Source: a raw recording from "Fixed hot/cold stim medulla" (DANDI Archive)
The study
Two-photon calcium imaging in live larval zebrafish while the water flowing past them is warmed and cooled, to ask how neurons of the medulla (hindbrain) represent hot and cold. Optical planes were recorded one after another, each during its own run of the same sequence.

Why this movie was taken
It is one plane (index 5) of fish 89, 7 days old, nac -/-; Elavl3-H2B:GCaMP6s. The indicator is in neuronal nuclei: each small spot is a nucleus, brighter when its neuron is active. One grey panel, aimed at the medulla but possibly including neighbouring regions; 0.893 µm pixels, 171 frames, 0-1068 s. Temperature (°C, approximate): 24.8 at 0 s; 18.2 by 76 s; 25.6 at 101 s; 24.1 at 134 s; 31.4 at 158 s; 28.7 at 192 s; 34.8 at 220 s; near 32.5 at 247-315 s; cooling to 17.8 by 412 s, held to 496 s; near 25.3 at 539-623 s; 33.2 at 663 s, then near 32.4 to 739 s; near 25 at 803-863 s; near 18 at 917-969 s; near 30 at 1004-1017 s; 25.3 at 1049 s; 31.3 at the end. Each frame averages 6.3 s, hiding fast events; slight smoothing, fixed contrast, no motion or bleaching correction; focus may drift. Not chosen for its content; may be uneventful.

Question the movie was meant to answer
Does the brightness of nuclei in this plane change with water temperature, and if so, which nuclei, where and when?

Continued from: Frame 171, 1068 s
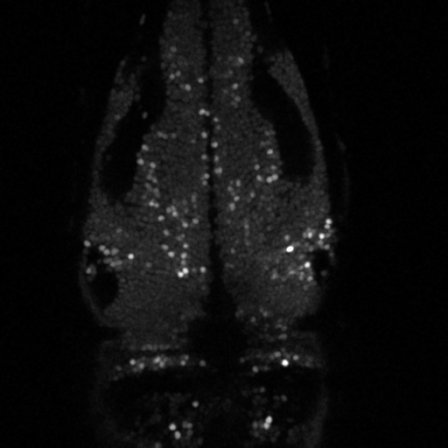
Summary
Temperature signals from somatosensory neurons probably reach hindbrain circuits, where spiking admits calcium and brightens nuclear GCaMP6s. Neurons of two lateral patches, apparently near the cerebellum, became active during each major cooling (50–82, 352–484 and 880–967 s). They held most of their activity through two cold plateaus, with partial adaptation, and quietened on rewarming (88–119, 490–547 and 980–1018 s). They also responded more weakly when heated water returned to about 25 °C (773–817 s), then partly faded, so cold level and recent cooling probably combine. Paramedian neurons toward the spinal cord often joined or led, but also flared in warming and steady water.

Heating recruited other lateral neurons, mainly on the spinal-cord side of the patches (214–232, 660 and 1068 s). The first two responses faded while the water stayed warm. One pair of lateral nuclei lit up on all three rewarmings from cold (101–107, 515–540 and 986–1005 s). Brief one-sided or widespread events (31, 220, 295–327, 490, 553, 666, 697, 993 and 1030 s) probably reflect swimming or arousal, mixed with movement. The largest, at 993 s, recurred at about the same time in other planes of this fish, so fast warming probably triggered it. The tissue plane moved reproducibly with each warming and cooling rather than drifting at random.

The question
Partly answered: brightness does change with temperature. The clearest cells are the bilateral lateral patches. They were strong at 75, 415, 465 and 967 s, nearly silent at 119, 258 and 547 s, and their centres stayed mostly quiet in the warmth at 660 and 1068 s. Because depth follows temperature, the best evidence comes from moments when the same plane was imaged at different temperatures: the patches were almost always brighter at the colder one. Heat-associated lateral clusters (232, 660 and 1068 s) are likely but sparser; about twice as many were bright as near 30–31 °C in matching planes. Paramedian cells are at most partly cooling-linked, caudal strips may only reflect depth, and the lateral rows show no consistent tuning. Moving depth prevents tracking many nuclei, coarse timing blurs level against rate, and unrecorded swimming leaves sensory and motor contributions unresolved.

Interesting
1. Cold-patch neurons may combine temperature level with recent cooling. They began to join near 27–28 °C on both falls from heat (352 and 785 s), then partly faded at a steady 25 °C (817–861 s) to about their brightness near 24 °C at the start. Silence near 25 °C after cold (547 s) was seen in another plane, so dependence on thermal history is unproven. Moderately sure of the recruitment temperature; test by reaching one temperature from above and below with the plane held fixed.

2. The hindbrain-wide burst during fast warming (993 s) spared the cold patches and recurred within a frame in a separate run through another plane. Rapid warming after prolonged cold may release a vigorous escape or struggle. Fairly sure it is stimulus-linked, less sure what it commands; test by recording tail or motor-nerve activity, with paralysis to remove movement, and by varying warming rate.

3. One-sided bands beside the dark zone flared at 31 and 490 s, under different thermal conditions, and may be turn commands. A paramedian column on the same side (660 and 1068 s) appeared whenever its plane was in view, so it is probably not warming-linked output. Low to moderate confidence; test with volumetric imaging and simultaneous tail recording.

